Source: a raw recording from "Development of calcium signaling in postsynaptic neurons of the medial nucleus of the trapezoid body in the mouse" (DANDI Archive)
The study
The MNTB is an auditory brainstem relay of glycinergic neurons, each driven by a giant glutamatergic synapse, the calyx of Held. The authors imaged calcium in brainstem slices from mice aged one day to three weeks, spanning hearing onset (about day 12), while giving transmitter receptor agonists or trains of electrical stimuli.

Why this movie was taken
It is one of many recordings made to compare calcium signalling across ages and stimuli; nobody chose it for what it shows, so it may be uneventful. Mouse, postnatal day 14, sex not recorded; electrical stimulation at 50 Hz, stimulus times not stored. Widefield GCaMP fluorescence, brighter when calcium rises. Left: fluorescence at fixed contrast, not bleach-corrected. Right: dF/F against each pixel's running 40 s median after removal of a linear trend (black -1.7%, dark grey none, white +5.0%); slow or sustained changes are suppressed. There, paired light and dark edges suggest tissue movement; horizontal bands or uniform shifts may be optical. Motion is uncorrected. The clip runs 0 to 192.3 s in 97 frames, about 2 s apart (every second raw frame; raw frames 31-223 of 240), so its zero is not the recording's start. Pixels binned 4x4; scale not recorded; view possibly rotated or mirrored.

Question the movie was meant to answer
Does fluorescence in MNTB cells change during the recording with 50 Hz stimulation at this age, and if so when, where and in which cells, as distinct from movement or optical shifts?

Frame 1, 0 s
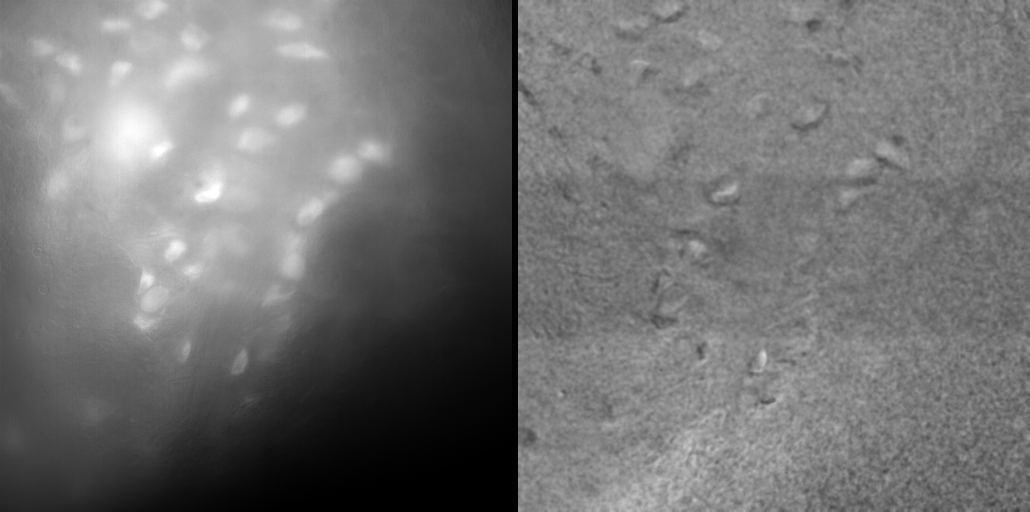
The labelled cells are probably mostly MNTB principal neurons, glycinergic relay cells that invert excitation from the cochlear nucleus into inhibition for other auditory brainstem nuclei. In each, a calyx of Held releases glutamate onto the soma, AMPA and NMDA receptors depolarise it, and calcium enters through NMDA receptors and voltage-gated channels before pumps, exchangers and buffers clear it. At P14, just past hearing onset, work elsewhere shows faster AMPA currents, fewer NMDA receptors and strong potassium currents that keep spikes brief, so each spike may admit little calcium. A 50 Hz train tests whether that entry still outpaces clearance.

Here a few dozen GCaMP-bright somata lie scattered through the slice, thinning out toward a dim region that is either unlabelled or poorly lit. Their resting brightness differs, which could reflect expression, depth or basal calcium; the broad glow is probably an out-of-focus cell or cluster.

The population shows no clear shared calcium rise now. Most dF/F signals are paired light and dark rims on somata, indicating slight tissue movement, while the horizontal band ignores cell borders and is likely optical. One small, elongated soma at the sparse end looks brighter throughout, but its dark edge leaves movement as an explanation.

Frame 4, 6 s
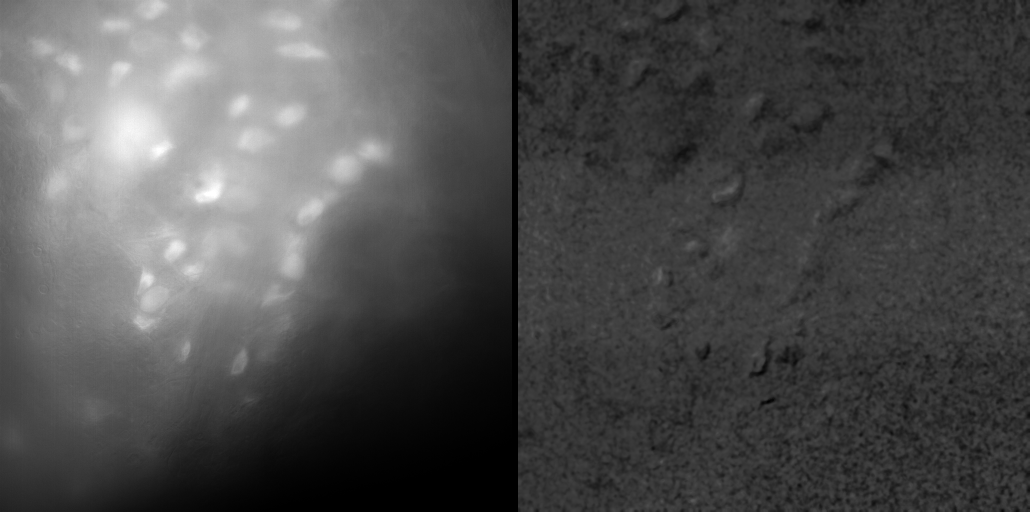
The MNTB neurons most likely stay near resting calcium over these 6 s, since no soma brightens convincingly as a whole. In a slice the calyces have lost their cochlear drive, so without stimulation few principal cells would be expected to fire, and pumps and exchangers would hold calcium low. Because the stimulus times are unknown, this quiet could mean no train has arrived or that one admitted too little calcium to see.

The dF/F drop by 6 s is unlikely to be calcium clearance: fluorescence falls by 1 to 2% in dim, cell-poor tissue as well as among the somata, partly in broad bands that cross cell borders, so it is probably optical. The elongated soma at the sparse end loses its earlier brightness and keeps a sharp dark rim, which favours movement over a calcium signal.

One diffuse patch among the central cells behaves differently. It gains about 0.5% on its surroundings between 2 and 6 s while the slice barely moves, so an out-of-focus neuron or process may be starting a small spontaneous calcium rise, although a local focus change is not excluded.

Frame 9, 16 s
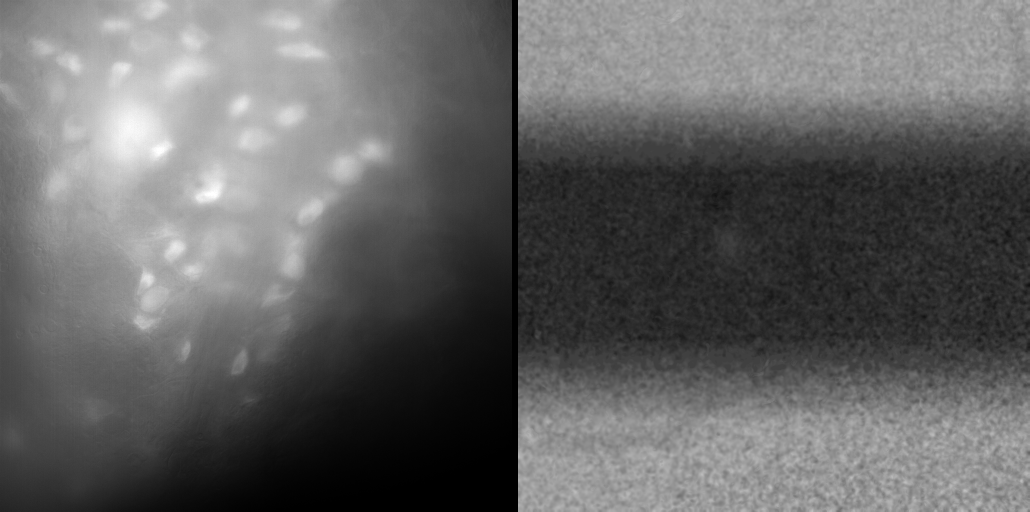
The MNTB neurons still show no shared calcium response, and the abrupt jump at 16 s is almost certainly not synaptic. Calcium entering through receptors and channels would brighten individual somata. Instead, two broad, straight-edged bands brighten within one 2 s step, including tissue without visible cells, and the gain is proportional to resting brightness; no soma stands out from its surroundings. This points to illumination or exposure, although a small response could be hidden beneath it.

The diffuse patch among the central cells remains brighter than its surroundings through 16 s, though it has eased since its 6 s peak, even as the movement rims on nearby somata fade. It overlies a blurred glow, so one or a few deeper neurons or processes may have raised their calcium slightly, probably through spontaneous activity, and be slowly clearing it. A slow focus shift could look the same, and a signal in one place cannot be tied to a 50 Hz train.

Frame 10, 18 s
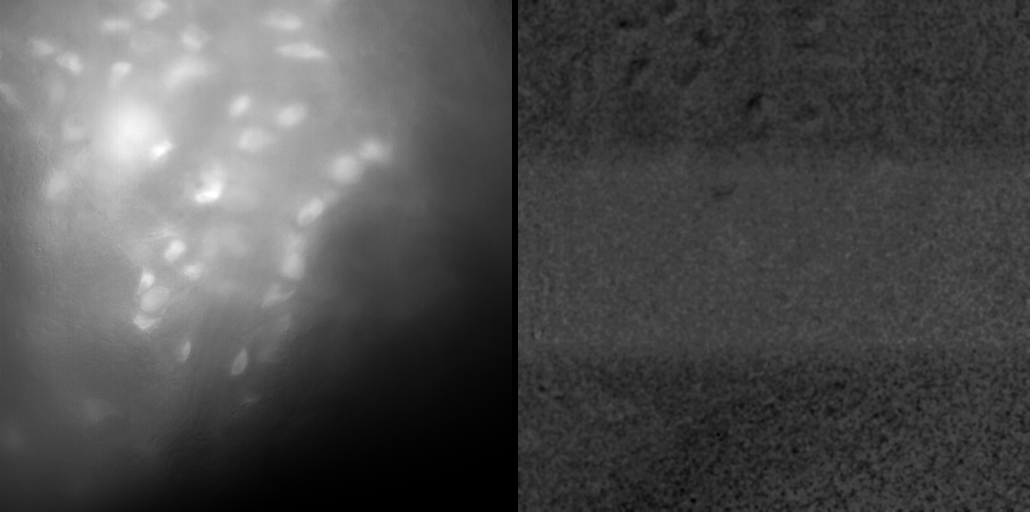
The MNTB principal neurons still show no response to a stimulus train. The 16 s band jump has reversed within one 2 s step, with the outer bands falling slightly below baseline and the middle strip rising slightly, in cell-poor tissue as well as among the cells. This supports an illumination cause, because calcium leaving neurons through pumps and exchangers would fade soma by soma.

With the bands mostly gone, several somata in the more densely labelled part, and the brightest central one, carry small dark marks. These are mostly patchy or along one edge rather than filling the cell, so a slight offset from the position that dominates the baseline is likelier than a fall in calcium.

The diffuse central patch has now fallen back to the level it had at 0 s relative to its surroundings. A rise to 6 s followed by a steady fade over about 12 s, with little slice movement, is the time course of a small spontaneous calcium event in a deeper neuron or process, though its identity is unknown and slow focus drift is not excluded.

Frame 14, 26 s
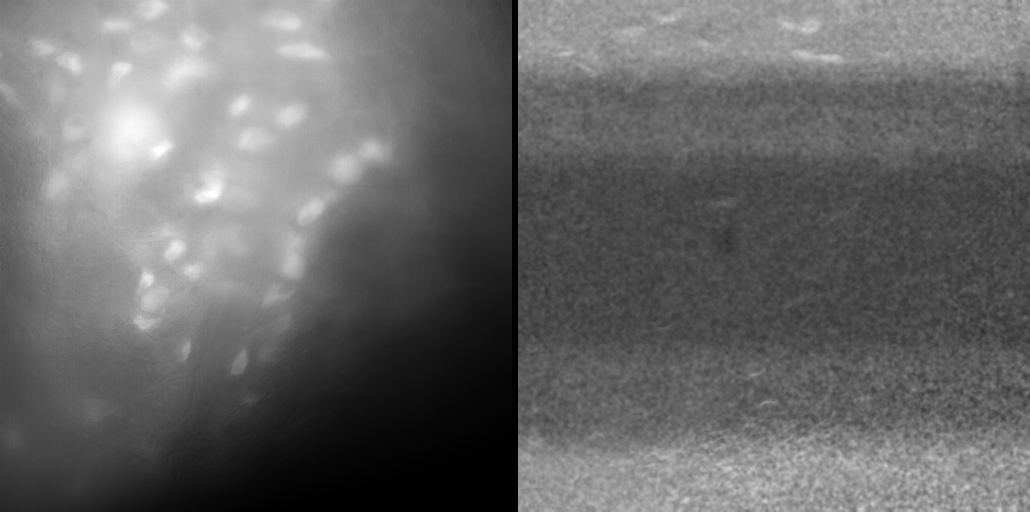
The MNTB neurons still give no convincing response to a train. The sharp brightening at 26 s follows outer bands that had stayed dark through most of 20 to 24 s, and it spans cell-poor tissue too, so it is again optical rather than synaptic.

Across the same frames dark marks on somata in the densely labelled part deepen and thin, and at 26 s several of these cells, and the two small ones at the sparse end, instead carry bright crescents or streaks. Yet the slice stays almost still from 18 to 26 s and the upper somata keep their brightness relative to neighbouring tissue, so neither a new shift nor many neurons losing and regaining calcium fits. The marks more probably come from a baseline drawn from moments when the slice sat slightly elsewhere.

Two changes are less rim-like. A soma along the border of the labelled area is about 0.3% brighter from 20 to 24 s, perhaps spontaneous activity, and fades by 26 s. The central patch has lost its early brightness by 22 s and is flat afterwards; the small dim spot left there fits a baseline that still contains that earlier rise.

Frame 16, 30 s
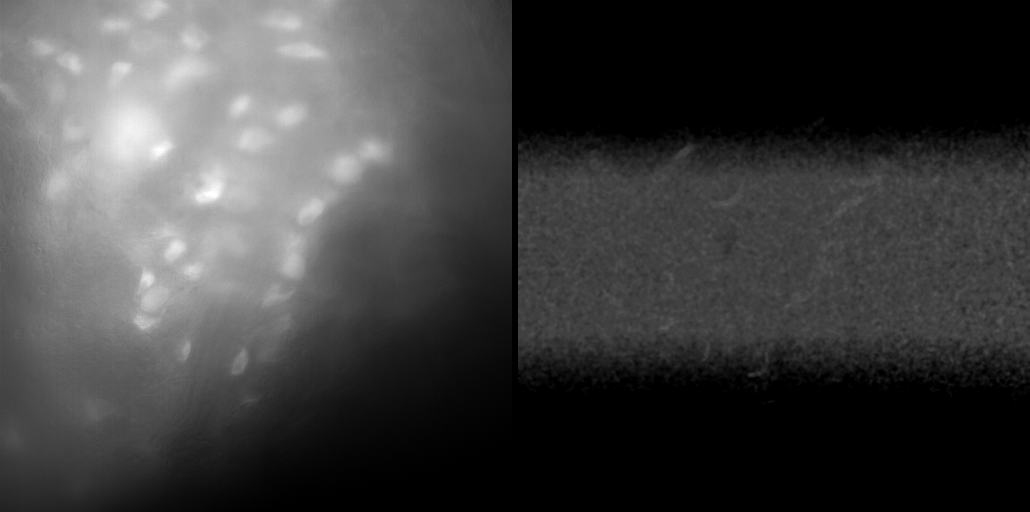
The MNTB principal neurons still show no recognisable response to a train. The collapse of the dF/F signal at 30 s is not calcium leaving cells: the two outer bands, still bright at 28 s, drop below the display floor within one 2 s step in labelled and cell-poor tissue alike, while the middle strip stays near baseline. The loss is about 5% and proportional to resting brightness, as a dip in illumination or exposure would produce, and any modest response in somata under the dark bands would now be hard to see.

In the readable strip, the brightest central soma, the soma beside the broad glow and the labelled border carry thin light crescents or streaks from 28 to 30 s. Calcium entering through receptors and channels should brighten whole somata, so these edges suggest the slice has shifted very slightly. The dim spot in the central diffuse patch is fainter, but the patch itself has not changed since 22 s, so the spot is the baseline catching up rather than calcium still settling.

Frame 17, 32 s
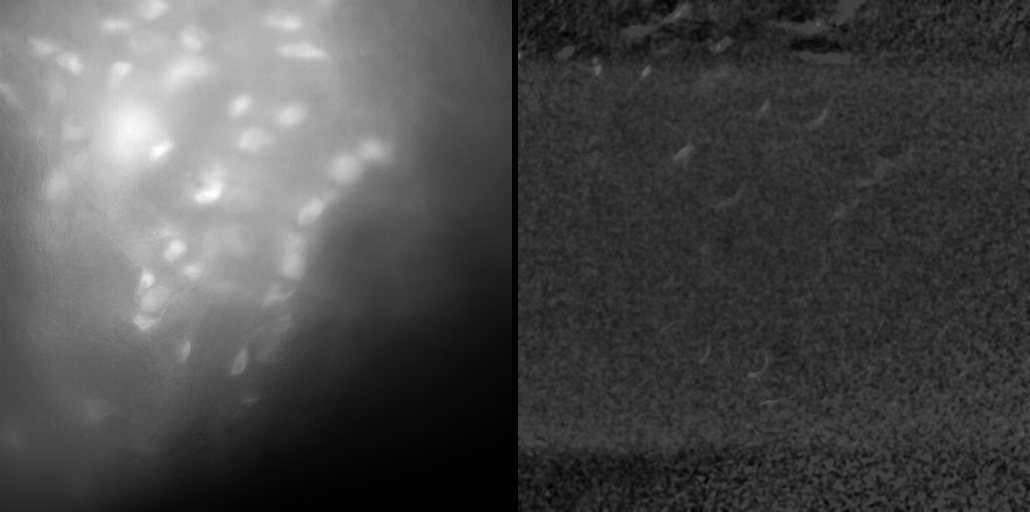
The MNTB principal neurons still show no shared calcium rise. With the dark bands mostly lifted by 32 s, somata hidden at 30 s can be read again, and none has clearly brightened as a whole. The recovery took one 2 s step and included cell-poor tissue, so it reflects the end of an optical disturbance rather than calcium entering cells.

Somata from the dense region to the sparse end carry thin light crescents, mostly on the same side of each cell. Calcium spreading from synaptic entry would tend to fill the soma, whereas a common edge direction fits the whole slice having shifted very slightly, as suggested at 30 s. The soma beside the broad glow is the nearest exception, with a more compact bright patch, but it is small and bright enough at rest for the same shift to produce it. The dim spot in the central diffuse patch has almost gone as the baseline leaves the early rise behind, so any spontaneous event there is over.

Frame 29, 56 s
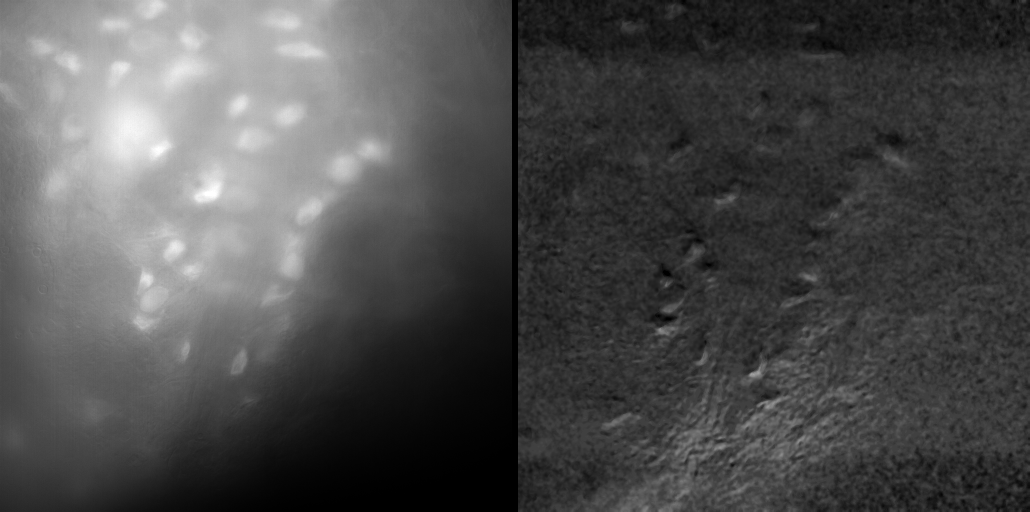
A small cell or process at the sparse end probably raises its calcium spontaneously, while the MNTB somata at large show no shared response. Just beyond the larger sparse-end soma, toward the dim tissue, a compact spot gains about 1% on its surroundings between 34 and 38 s, holds to about 46 s and fades by 56 s. It starts before the larger slice movements and stays filled when they are allowed for, so calcium in a deeper neuron, a dendrite or a glial cell fits best; its slow course and confinement to one place argue against a train driving the population.

Between 48 and 52 s a second, broader signal appears in the fibrous, cell-poor tissue beyond the sparse end and persists at 56 s, with fine streaks over a broad rise. Here movement is the likelier cause. At 44 s many somata had light edges on one side and dark edges on the other; these faded by 48 s and reversed by 52 s, as the slice moved toward the sparse end, carrying brighter tissue into a dim zone where small displacements give large fractional changes. A small neuropil response could be mixed in.

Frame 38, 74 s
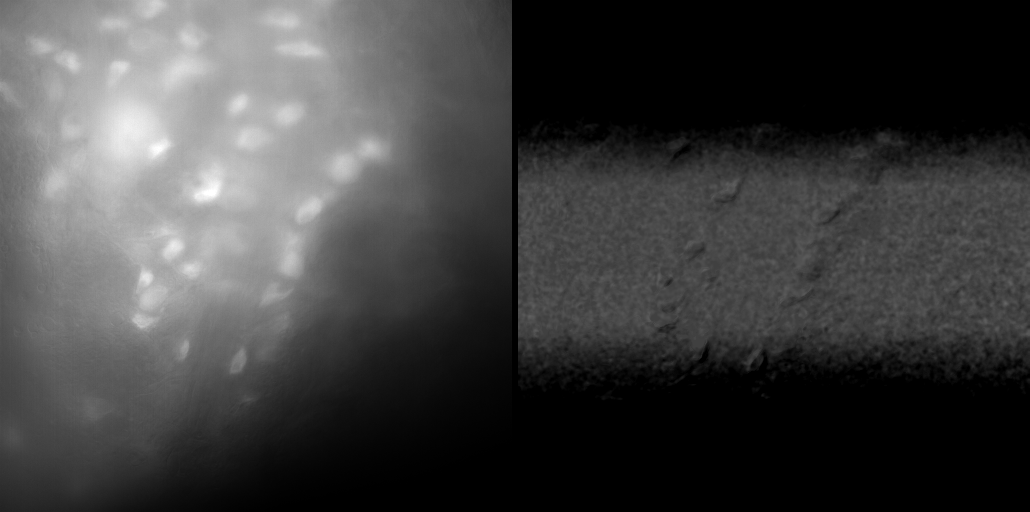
The MNTB principal neurons still show no postsynaptic calcium rise, and the signal in the fibrous tissue beyond the sparse end now looks even less like a response to a train. It fades between 56 and 62 s, is gone by 64 s, and returns weakly at 68 s, just as light edges reappear on the sides of many somata facing that tissue; by 72 s both have largely gone. Calcium in axons or glia would have no obvious reason to follow soma edges in both episodes, whereas a slice rocking back and forth would couple them. A small neuropil contribution cannot be ruled out.

The dF/F collapse in the two outer bands, present by 72 s and continuing at 74 s, crosses labelled and cell-poor tissue alike, so it is probably optical, as at 30 s, and it hides many somata. In the readable strip, somata along the labelled border and in the dense cluster carry faint dark marks at 74 s, mostly edges or patches, more consistent with renewed displacement than calcium clearance.

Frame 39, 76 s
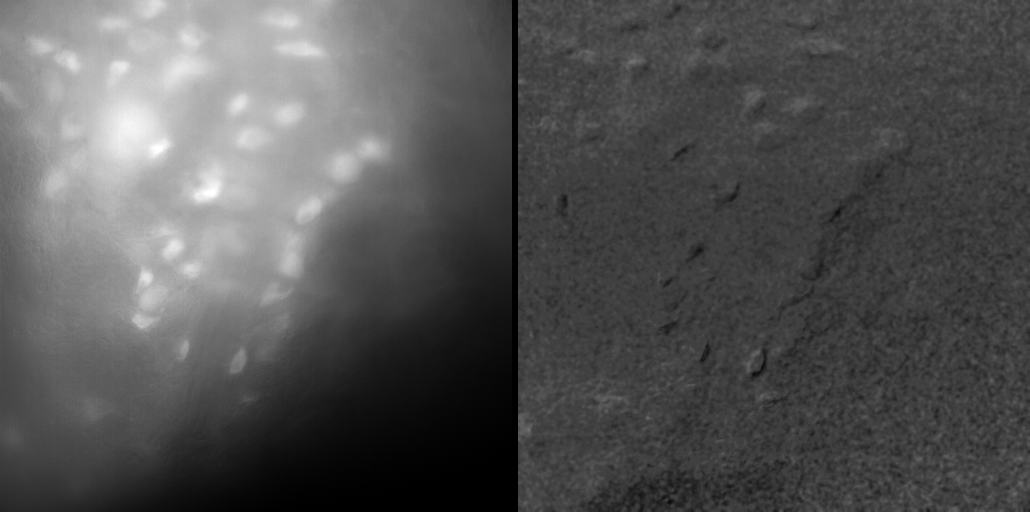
The MNTB principal neurons still show no clear postsynaptic calcium rise. As at 32 s, the dark bands lift within one 2 s step, in labelled and cell-poor tissue together, which marks the end of an optical disturbance rather than calcium refilling cells.

The somata uncovered by this include a few in the upper dense group with soft, light patches, broader than the usual crescents. Modest calcium entry could produce these, but most have a dark side facing the sparse end. The brightest central soma, the cell beside the broad glow and the labelled border also carry dark edges on that side, sharper than at 74 s. The shared polarity suggests the slice has shifted away from the sparse end, opposite to the 52 s displacement; a slight focus change could soften the edges in the deeper, blurred cells.

Because the bands hid the upper somata at 74 s, their patches have no visible onset and cannot be tied to a train.

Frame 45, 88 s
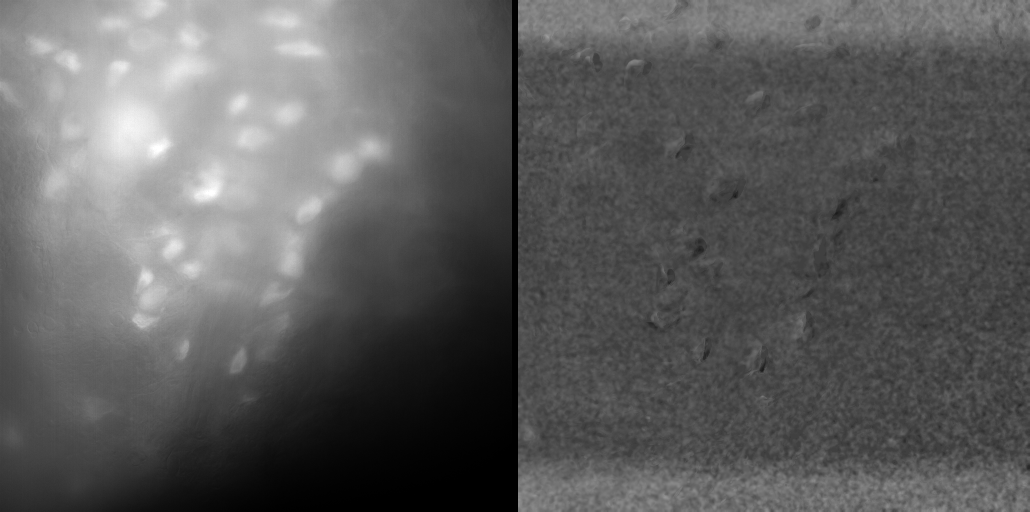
The MNTB principal neurons still show no postsynaptic calcium rise; the slice moves instead. Between 76 and 80 s the displacement suggested earlier grows, so that somata from the dense group to the sparse end, and the fibres between them, take on light edges on one side and dark edges on the other. The soft patches seen in the upper somata at 76 s become two-toned in the same way, which weakens calcium entry as their cause. By 82 to 84 s the edge orientation has turned, with light now toward the lower margins of several clustered cells, so the tissue probably shifted along a different axis before the pattern faded by 88 s. Calcium clearance would not rotate these edges.

One dim soma low on the labelled border keeps a faint, fairly filled light patch at 88 s. Spontaneous activity is possible, but the patch emerged during the movement and is too weak to call a response. The outer bands brightening at 88 s cross cell-poor tissue and are again probably optical.

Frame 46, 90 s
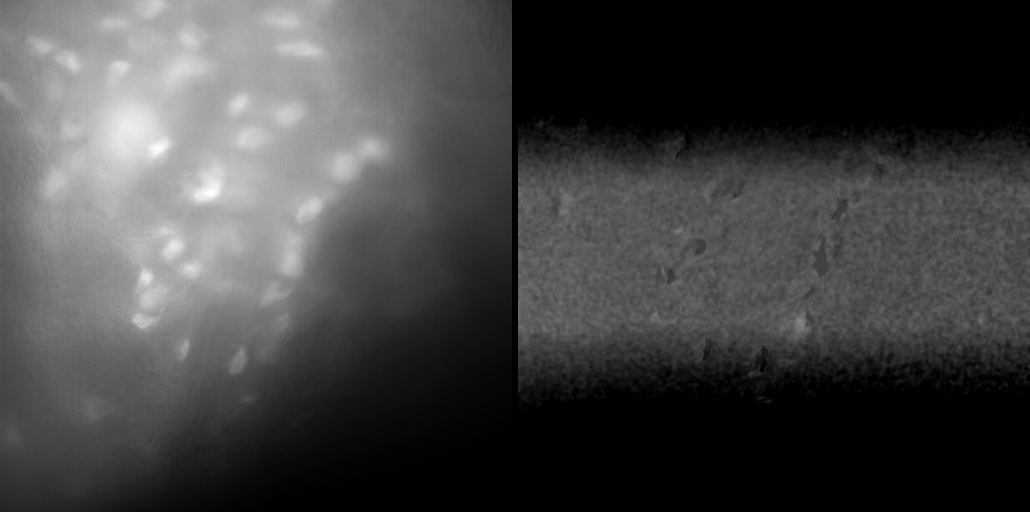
The MNTB principal neurons still give no recognisable response to a train. The dF/F collapse at 90 s replaces bright outer bands with dark ones within one 2 s step, through labelled and cell-poor tissue alike, as at 30 and 74 s. It takes away about 5% in proportion to resting brightness, so it is an illumination or exposure change, and it hides the upper somata.

In the readable strip, several somata in the dense cluster and along the labelled border look darker and more evenly filled than at 88 s. This is not calcium clearance: the fluorescence of these cells relative to the tissue around them does not fall between 88 and 90 s. The marks instead come from a baseline taken while the slice sat elsewhere.

The dim soma low on the border is different. It gains about 0.4% on its surroundings in this step while the slice moves by less than a hundredth of a soma's width. A small calcium rise in that one cell is therefore plausible, but its brightness has been creeping up throughout the recent movement, so displacement or focus is not excluded.

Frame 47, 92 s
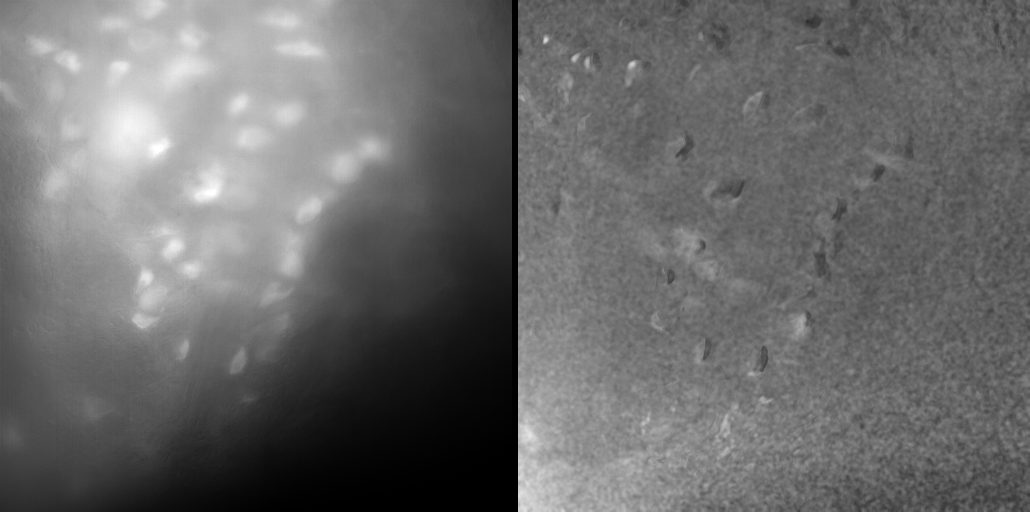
Some MNTB neurons now raise their calcium, and a stimulus train is the likeliest cause. Between 90 and 92 s two neighbouring somata in the dense cluster and the dim soma low on the border brighten across their whole outlines, by roughly 1.5 to 2%, or about 0.7% more than adjoining tissue, and two fainter bodies beside the cluster follow weakly. The slice stays still in this step, so movement cannot produce filled cells. Around them the tissue rises more diffusely, by about 1% among the cells and on the cell-poor side away from the dim tissue, but only 0.4% toward that tissue. Out-of-focus somata, dendrites or labelled axons could carry this part; some of it may be optical.

The train time is not stored, but in three 100 Hz recordings of this study with the same frame window, one from this animal, a broader and mostly larger rise begins in this same 2 s step. Here only a few somata stand out. Stimulated axons may reach only some calyces, and brief spikes with few NMDA receptors may admit too little calcium in the rest. The dark flanks on other somata reflect a displaced baseline.

